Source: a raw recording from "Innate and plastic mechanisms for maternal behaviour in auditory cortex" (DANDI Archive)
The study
The authors image calcium in excitatory or inhibitory neurons of the auditory cortex of female mice during pure tones, recorded pup distress calls and tempo-morphed calls, and ask how much cortical sensitivity to pup calls is innate and how experience with pups and oxytocin shape it.

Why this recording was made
It is one of many, not chosen for its content. Mouse NV28 (C57BL/6), a virgin female co-housed with a mother and litter and tested for retrieval every 12 h, was recorded at naive baseline, at first retrieval (this file) and 24 h later. In vivo two-photon imaging of inhibitory neurons; the calcium indicator is not named, and cells brighten as calcium rises with firing. One grey panel. Prototypical calls (most common interval between syllables) and non-prototypical calls were played; the session name suggests p26 (prototypical), j1a and j3a (non-prototypical). Sound times are not stored. About 3.9 frames/s; 58.62 s excerpt, raw frames 287-520 of 1220. A 5-frame running mean (1.3 s) and spatial smoothing blur fast events; fine flicker is photon noise. No motion or bleaching correction; fixed contrast; scale not recorded; orientation may be rotated or mirrored.

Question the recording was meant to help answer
Do inhibitory neurons change brightness during pup-call playback, which ones, and does this differ between call types?

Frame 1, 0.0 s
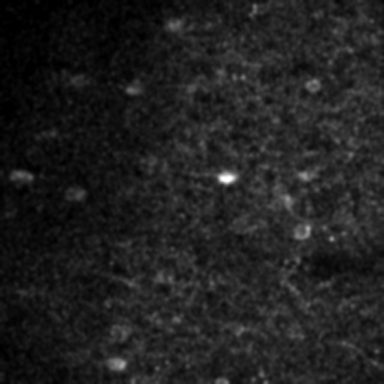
This is a patch of auditory cortex in a virgin mouse on the day she first retrieved pups, with the calcium indicator confined to inhibitory neurons. These GABA-releasing cells are a minority in cortex, which fits the dozen or so scattered cell bodies here. Between them lies a faint mesh that is probably their dendrites and axons, with a few resolved as thin curved processes. In other work, sound-driven excitation recruits such interneurons, whose inhibition shapes the timing and selectivity of neighbouring excitatory cells, and oxytocin can alter that balance. Spikes open voltage-gated calcium channels, so firing should brighten a cell; the playback asks whether calls with typical or altered syllable timing recruit them differently.

At this moment most cells hold low calcium. Several are dim rings, because the indicator stays in the cytoplasm and out of the nucleus, a sign of healthy cells. One central neuron far outshines the rest, with a thin neurite leaving its side. It may be firing now, but heavy expression, high resting calcium or an indicator-filled nucleus in an unhealthy cell would look the same; only a later fall or rise can separate these. The dim flank probably reflects weaker labelling or an overlying vessel rather than silent cells.

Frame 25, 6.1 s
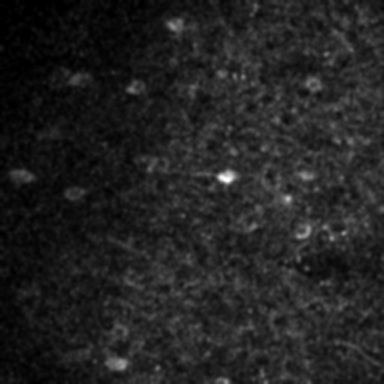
The inhibitory network shows no clear shared calcium response over these six seconds: no group of cells brightens together, as a strong common sound drive would be expected to produce. Without sound times, this cannot be called a failure to respond, since calls may not have been playing.

The central neuron stays by far the brightest but loses more than a third of its signal by about 4.4 s, then regains its starting level. That could be a slackening of firing as calcium is pumped out. However, the lower flank neuron dims at the same time, the tissue shifts slightly and fine detail in the mesh softens, so a brief movement of the brain probably makes much of this dip.

The central cell's lateral neurite ends about a quarter brighter than at the start although its soma has only returned to its first level, so the process may be gaining some calcium. Only at the very end do the mesh and the small spot between this cell and the ring-shaped neuron below begin to edge upward, too little yet to call a response.

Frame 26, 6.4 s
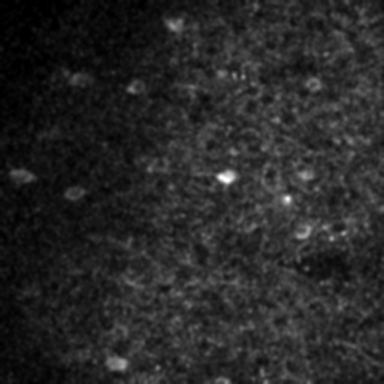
A shared calcium rise begins across the inhibitory network. In this quarter of a second the mesh of dendrites and axons gains about 15% over both the upper and lower field. The compact spot between the central neuron and the ring-shaped cell below gains about 30%, and two flank neurons gain roughly 10 to 20%. Because each frame shares most of its averaged data with the next, a step this large implies an abrupt event underneath, as a volley of common input or synchronous firing would produce.

The central neuron takes little part: its soma and lateral neurite brighten only slightly, and its signal remains strongest along the side and base of the soma, consistent with cytoplasm around a nucleus that holds less indicator.

Dark round gaps in the mesh, probably unlabelled cell bodies, stay where they were while the tissue around them brightens. That favours calcium entering the labelled processes over a new section of tissue. Whether a call, arousal or spontaneous activity drives the rise cannot be told without sound times.

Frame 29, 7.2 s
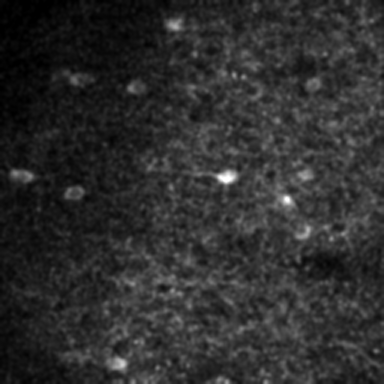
The shared calcium rise reaches its peak, and it spans the whole inhibitory network in view. Compared with 4 to 5 s, the mesh is up by roughly a third in the upper field and a half in the lower field. The compact spot has about doubled, and the topmost, leftmost and other flank somata are up by about half or more. These somata gain more than the mesh around them, so they are not merely lit by surrounding processes.

Recruitment is uneven. The upper-right neuron stays level and the ring-shaped neuron below the compact spot rises no more than its surroundings, so neither gives a response of its own. The central neuron brightens, but its clipped core hides the true size, and part of its gain is recovery from the earlier dip.

A depth shift does not explain a rise like this, because nearly everything brightens together while the dark gaps and probable vessel keep their places. In other work, cortical neuropil signals reflect the pooled activity of many axons and dendrites and are coherent over hundreds of micrometres (PMC5519560). A common drive to this network, from sound or from internal state, is therefore the simplest reading.

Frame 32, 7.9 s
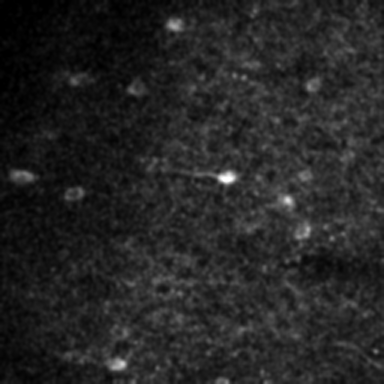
The shared calcium event is ending. The mesh of inhibitory dendrites and axons loses most of its gain within these 0.7 s, falling by about a fifth, while most cell bodies fall more slowly or by less. The leftmost and topmost somata keep most of their rise, and the compact spot, the neuron beside the central cell and another flank neuron lose part of theirs. Fine processes have much membrane for little volume, so they probably clear calcium faster than somata, and that order is what is seen here.

Abrupt onset followed by staggered decay is the course of a calcium transient, and it supports a brief common drive to the network over a change in the optical section.

The central neuron dims only slightly, in soma and lateral neurite together; the neurite looks sharper mainly because the mesh behind it has faded. Its basal process loses its gain. The compact spot remains well above its level before the event, so it was probably a genuine participant, either a small soma or a thick dendrite.

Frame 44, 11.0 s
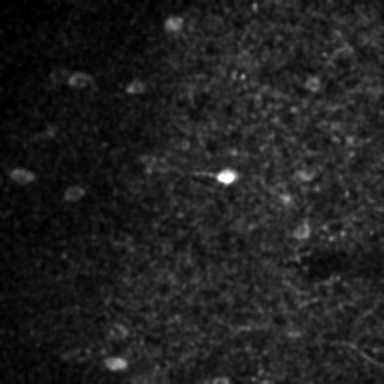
The central interneuron's signal climbs after the shared event has passed. It dips at 8.2 s, rises to its highest level so far at about 10.5 s, then slips slightly by 11.0 s. The dip comes with a brief tissue movement that softens the whole mesh, so part of the climb is simply the cell coming back into sharp focus. It nevertheless ends brighter than at 7.2 s, when the tissue was at least as sharp, which leaves room for real firing loading the cell with calcium.

The lateral neurite brightens with the soma to 10 s, then falls back toward a stub by 11.0 s while the soma stays high. A thin process clearing calcium faster than a large soma could do this. The clipped core hides the true size of the somatic rise.

A faint upper flank neuron and the topmost soma also brighten briefly between about 10 and 11 s, with little change in the mesh, so recruitment here is limited to a few cells. The compact spot and the leftmost neuron continue a gradual decline from their earlier rise, as calcium clearance would produce.

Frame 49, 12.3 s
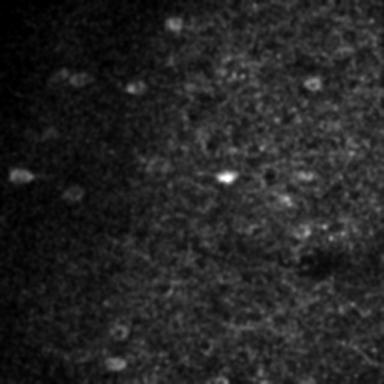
A second shared calcium rise gets under way, mostly after 11.5 s. By 12.3 s the mesh is up by roughly a fifth in the upper field and somewhat less in the lower. The upper-right neuron has gained about 30%, the leftmost flank neuron about a quarter, and the compact spot also brightens. The upper-right neuron did not respond at 7 s, so the active set differs between events, as it would if changing inputs recruited different interneurons.

The central interneuron goes the other way: its soma loses about a fifth of its signal, mostly by about 12 s, and its lateral neurite fades too. The tissue stays steady and sharp here, so calcium being pumped out after earlier firing is a reasonable explanation. Inhibition from the cells now rising is possible but untested.

The dark round gap beside the central cell stands out because the surrounding mesh has brightened. It is probably an unlabelled cell body, perhaps excitatory, or a capillary. The leftmost neuron shows a short process as its soma fills with signal.

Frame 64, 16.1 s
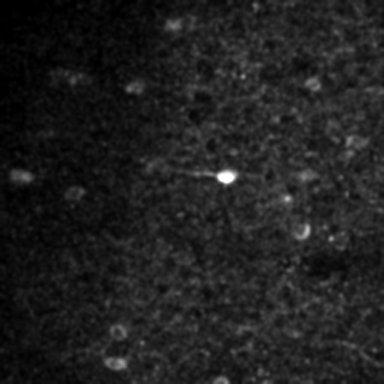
The second shared rise peaks and decays. The mesh reaches its maximum near 12.8 s, about a quarter above rest in the upper field. The upper-right and leftmost neurons peak at about 13.1 to 13.3 s, each roughly 50 to 60% above its level before the event, and the compact spot and a faint upper flank neuron rise with them. The mesh is back near rest by 14.3 s while the leftmost neuron falls more slowly. Mesh leading and somata lagging suits common input reaching fine processes first, although averaging limits the timing. The upper-right cell stays a ring, its nucleus excluding indicator.

The central interneuron is out of step: lowest at 13.6 s, it then climbs to about 15.9 s, close to its level at 10.5 s. Its lateral neurite nearly doubles as the soma rises, as sustained firing would produce. The tissue also moves slightly and sharpens over the same time, so movement probably contributes to the climb.

The mesh stays at rest during the climb, so if calcium is rising, it is in this cell rather than across the network.

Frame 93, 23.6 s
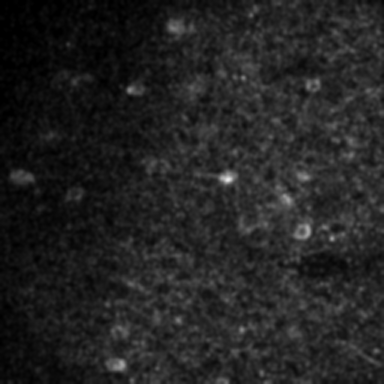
The central interneuron's signal falls to about 18 s, recovers near 19.7 s with its lateral neurite extended again, then declines to its lowest level of this interval near 23.0 s before turning up slightly by 23.6 s. Calcium loading and clearance over two bouts of firing could give this pattern. However, both low points come with small tissue displacements and softening of the whole mesh, so movement probably deepens them.

Softening also explains why the compact spot looks like a tight point when the central cell is bright and an elongated smear when it is dim. The recovery near 19.7 s is weaker in both soma and neurite than the rise at 16 s although the tissue is about as sharp, so some of the 16 s brightness may still be calcium.

The central cell's bright core is no longer clipped, leaving signal concentrated along the lower side, which suits a nucleus displaced upward. No shared rise involves the somata here. In the last half second the lower mesh and the lower flank neuron start to brighten, too briefly to judge.

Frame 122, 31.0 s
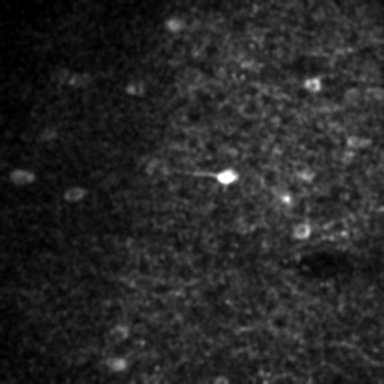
The inhibitory network shows three shared calcium events of different extent. Near 24.3 s the lower mesh and dim flank brighten; the lower flank neuron rises by about 60% from 23.0 s to 24.8 s, then declines. Near 29.4 s the mesh rises by roughly 15% across the field, with two upper flank neurons already elevated. From 30.5 s a stronger event starts in the upper field: by 31.0 s the upper-right neuron is up by about two thirds, and the compact spot, a profile near the tissue edge and the upper mesh rise with it. The lower mesh and somata hardly join. Different parts of the network can therefore be driven separately.

The upper-right neuron stays a ring as it brightens, so its nucleus still excludes indicator and firing is more plausible than a new cut through the cell.

The central interneuron is low near 23 and 26 s, when the tissue is displaced and softened, and high at 28.4 s. From 30.2 s it climbs to a clipped soma with its lateral neurite and basal process both strong. The basal process suggests a multipolar cell. A call, arousal or the animal's movement could underlie these events.

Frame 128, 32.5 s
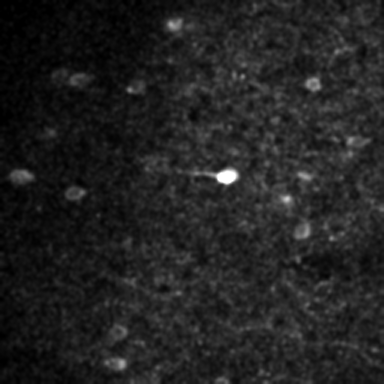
The shared calcium rise first grows, then decays. By about 31.7 s the upper-right neuron has nearly doubled from its level at 30 s, and the leftmost flank neuron and its nearest flank neighbour have joined, as has the topmost soma. The central interneuron's lateral neurite has more than doubled. The upper mesh is about a third above rest while the lower mesh changes little, so the drive is concentrated in one part of the tissue.

By 32.5 s the upper mesh has returned to rest and the upper-right neuron has lost most of its gain, while the flank somata retain part of theirs. Abrupt onset followed by quick loss from fine processes and slower loss from somata is the expected course of calcium influx and clearance.

The central soma peaks at about 32.0 s and barely declines, but its lateral neurite falls by a third and its basal process returns to rest. Thin processes have more membrane per volume, so they should clear calcium first; clipping hides part of the somatic fall. The tissue is steady and sharp throughout, which makes a new depth an unlikely cause.

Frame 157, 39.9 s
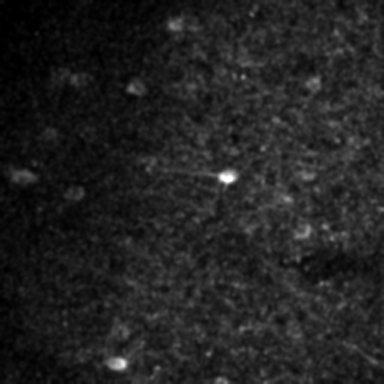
A lower flank interneuron gives the clearest single-cell calcium transient so far. Its soma doubles between about 35.5 and 37 s as short processes appear, then falls slowly and is still well above its 32.5 s level at 39.9 s. A fast rise and slower fall fit a burst of firing followed by clearance. The tissue is sharp at the peak, but it was equally sharp at 31.5 s when this cell was dim, and the cell stays elevated through a later softening, so movement is not the main cause.

The cell did not join the upper-field event at 31 s. Now the mesh of the lower field rises by roughly a fifth with it, and the ring-shaped neuron just above brightens slightly before dimming by 38.9 s. Local recruitment of this part of the network is therefore likely.

The central interneuron drops to 35.1 s, recovers by 37 s, dips near 38.9 s and rises again with its basal process traceable. Both low points accompany tissue displacement, so movement contributes, though the fall from 32.5 s begins while the tissue is still steady and probably includes calcium clearance. A small rise in the upper mesh near 34.2 s passes quickly.

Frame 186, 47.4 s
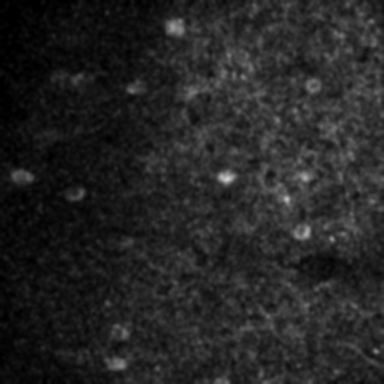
The upper mesh of inhibitory processes brightens by about a quarter between 46.6 and 47.4 s, and the topmost soma rises by half with it, more than the mesh around it. The lower mesh barely changes and the upper-right neuron gains little, so this is a local event in the upper field that recruits a different cell from the earlier ones. Common input to that region is the likeliest cause. The tissue is also displaced and softened at this moment, but equal softening at 23, 26 and 35 s brought no such brightening of the mesh.

The central interneuron fluctuates rather than holding steady: it is low near 41 and 43.3 s, high near 42.2 and 44.6 s, then declines gradually before a sharper drop at the end, when both its neurites vanish. Tissue displacement at the low points probably contributes, while the slow decline from 44.6 s may include calcium clearance.

The lower flank interneuron's signal falls to rest by about 43.3 s, rebounds slightly and falls again. That completes a fast rise and slow decay and strengthens its transient as firing.

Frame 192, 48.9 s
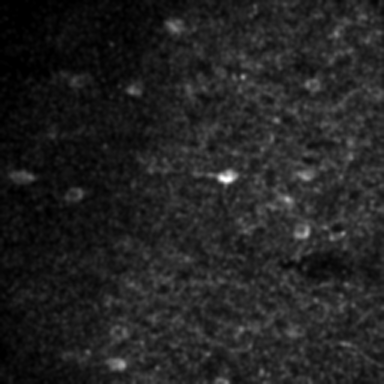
The local event in the upper field passes. The upper mesh holds its gain until about 47.6 s and is back near rest by 48.6 s; the topmost soma peaks at about 47.9 s and returns to rest by 48.9 s. Soma lagging mesh by a fraction of a second, then both clearing, fits a brief calcium transient in this cell and its surroundings.

The central interneuron follows a different course: it falls further to 48.1 s, then regains much of its signal by 48.9 s. The tissue reaches its largest displacement yet at 48.1 s and the mesh is soft, then both recover, so the fall and much of the return are probably movement rather than firing. The lateral neurite reappears with the soma, and the basal process shows only faintly.

The central soma is now a cup with a notch in its dimmer upper side, the best support yet for a nucleus excluding indicator, against a filled, unhealthy cell. The neuron beside it loses a little signal. No shared rise among somata appears in these 1.5 s.

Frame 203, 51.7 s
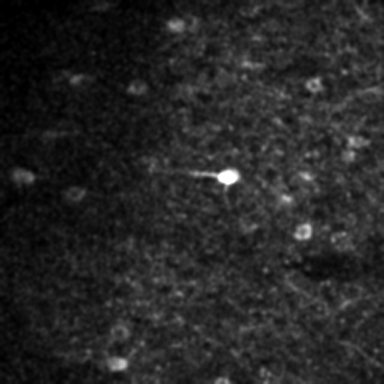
Several interneurons brighten together again, mostly between 50.7 and 51.7 s. The central neuron's soma rises to full clipping while its lateral neurite and basal process both strengthen by more than half, as a burst of firing spreading calcium through the cell would produce. The upper-right neuron gains about 30% and remains a ring. The ring-shaped neuron below the compact spot gains about 25%, and a profile near the tissue edge gains about half. A soma touching the topmost neuron begins to rise, and the mesh is up modestly across the field. The compact spot, strong in the event at 31 s, hardly joins, so membership overlaps but is not the same.

The tissue starts to slide sideways at about 50.3 s, just before the rise, and is displaced at the peak, but the mesh stays sharp. It was not displaced sideways in this way at 31 s. Some of the same cells therefore brightened at two different tissue positions, which favours shared recruitment over a return to one plane.

The animal's movement or arousal may drive both the slide and the firing, and a call could drive all three. The flank somata hardly join.

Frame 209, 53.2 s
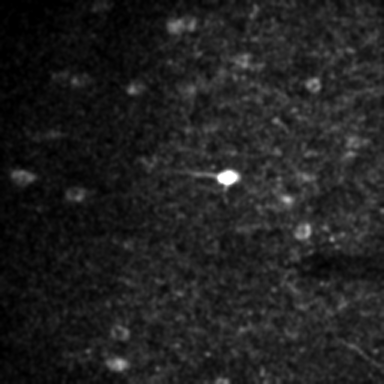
The shared calcium rise decays, but at different rates in different cells. The mesh falls back toward rest within about 1.5 s. The ring-shaped neuron below the compact spot holds its signal to about 52.2 s and then drops, the profile near the tissue edge loses much of its gain, and the upper-right neuron declines only gradually. Fine processes clearing calcium faster than somata would give this spread.

The central interneuron's soma stays clipped and near its maximum. Its lateral neurite weakens by about a quarter while its basal process peaks near 52.7 s and then slips. Continued firing could keep the soma loaded, although clipping hides any modest fall.

The soma touching the topmost neuron now becomes a distinct bright neighbour, nearly doubling from its level at 50 s to peak near 52.7 s. It rises while the mesh is already fading, so this is probably its own calcium increase rather than a wider network event or a new cut through the pair. The tissue slides back over the same interval, but that alone would not brighten one cell of a touching pair so selectively.

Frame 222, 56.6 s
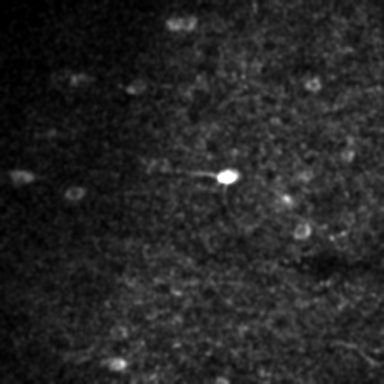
A modest shared calcium rise returns near the end of this interval. By 56.6 s the lower mesh is up by about a quarter from its low point and the upper mesh by about a tenth. The upper-right neuron regains signal after falling to rest near 54.8 s, and the compact spot and lower flank neuron brighten as well. The tissue also comes back into sharper focus here, which helps small bright structures, but sharpening should not raise the mean level of the mesh.

The soma touching the topmost neuron remains elevated throughout, dips at 54 s and again near 55.5 s, and is at about its highest by 56.6 s. Its prolonged signal suggests repeated firing or slow clearance, independent of the brief mesh events.

The central interneuron's soma stays near clipping apart from a partial fall to about 56.1 s, then recovers. Its lateral neurite and basal process fall and recover with it, so the whole cell changes together. Some softening of the tissue near 55.8 s contributes, and renewed firing may add to the recovery.

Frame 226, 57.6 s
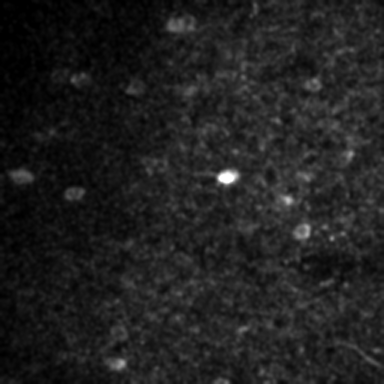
The modest shared rise decays over this second. The lower mesh loses about a fifth of its signal and the upper mesh about a tenth. The upper-right neuron, the lower flank neuron and the soma touching the topmost neuron each fall by about 20 to 30%. The ring-shaped neuron below the compact spot and the leftmost neuron largely hold theirs, so this is not a uniform loss of light. A common input that ends, followed by calcium clearance at different rates, fits best.

The central interneuron takes part. After a slight further rise its soma narrows and loses signal, its lateral neurite falls by more than a third to a faint trace and its basal process fades. Thin processes have more membrane per volume to pump calcium out, so a larger fractional loss in the neurite is expected.

The dark gap beside this cell persists as the mesh around it fades, as an unlabelled cell body or capillary would. The tissue begins to shift again only toward the end of the interval, so movement is probably a minor part of the decline.

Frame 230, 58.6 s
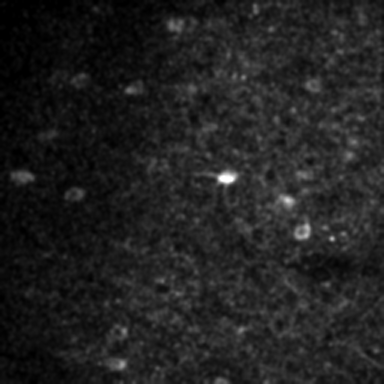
The central interneuron's soma and processes dip together and recover together. The soma falls to about 58.4 s, the lateral neurite and basal process reach their lowest at about 58.1 s, and all three are rising again by 58.6 s. The tissue is displaced and the mesh softened at 58.1 to 58.4 s, so a small brain movement probably makes most of this dip, on top of any calcium still clearing from the preceding bout.

The mesh reaches a low near 58.1 s and recovers slightly, and the upper-right neuron stays near rest. The ring-shaped neuron below the compact spot and the spot itself gain about 10 to 15%, which may be a small calcium rise but is too short to judge. The soma touching the topmost neuron has returned to rest.

The excerpt ends with the network quiet after several brief shared calcium events. The lower flank neuron's transient near 37 s and the upper-right neuron's near 13 and 31 s are the clearest in single cells. Without sound times, neither recruitment by pup calls nor a preference between call types can be judged.

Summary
Inhibitory neurons in auditory cortex release GABA onto their neighbours; in other work, this shapes the timing and selectivity of sound responses. Firing admits calcium, which brightens the indicator until pumps clear it. Here about a dozen scattered interneurons lie in a mesh that is probably their dendrites and axons, and several stay rings because the nucleus excludes indicator.

The network repeatedly produced brief shared calcium rises. The largest, near 7 s, raised the mesh by a third to a half across the field together with most flank somata, the topmost soma and the compact spot. Others came near 13, 24, 29, 31.5, 47.5, 51.7 and 56.5 s. Some spread widely, while those near 24 and 37 s favoured the lower field and those near 31.5 and 47.5 s the upper. Mesh rose abruptly and fell within a second or so; somata often fell more slowly.

Each event engaged a different set of cells. The upper-right neuron skipped 7 s, then rose by about half at 13 s and nearly doubled at 31.5 s. A lower flank neuron doubled between about 35.5 and 37 s and decayed by 43.3 s. The central neuron stayed by far the brightest, with soma and processes usually changing together. Many of its dips came with small tissue displacements and loss of sharpness, but its high levels near 31 to 33 s and 52 to 57 s exceed what movement explains.

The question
Inhibitory neurons do change brightness in this excerpt, both together and singly: the mesh and several somata in the shared events, and the lower flank neuron, upper-right neuron and a soma touching the topmost neuron in their own transients. Most of these are probably calcium, because fixed dark gaps kept their places and comparable tissue movements at other times did not brighten the mesh. Whether pup calls caused them, or whether call types differ, cannot be answered, because sound times and call labels are missing. Similar brief mesh rises appear in recordings with only prototypical calls and in this mouse's naive recording with pure tones, so they are not specific to pup calls or to experience.

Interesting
1. The shared events engage changing subsets of cells and parts of the field. Each could be a sound response, an arousal shift or spontaneous activity. In other work, neuropil reflects pooled activity of many processes (PMC5519560), and in striatal cholinergic interneurons it often precedes somatic signals (PMC6338468). Confidence is high that the rises occurred, moderate to high that they are calcium, low in their cause. Aligning many repeats to sound times would test this.

2. The rise at 51.7 s came with a sideways slide of the tissue. Arousal or locomotion could both move the brain and drive interneurons; in auditory cortex, arousal raises some somatostatin and other neurons and lowers others (PMC10216262). Confidence in a link is low. Pupil and running measurements with a calcium-insensitive reference channel would separate these.

3. The central interneuron far outshines its neighbours. It could be a tonically active subtype or simply express more indicator; its dim upper side at 48.9 s favours an excluded nucleus over a filled, unhealthy cell. Confidence is high in the brightness, low in the cause. A calcium-independent second fluorophore, targeted recording and subtype staining would test this.

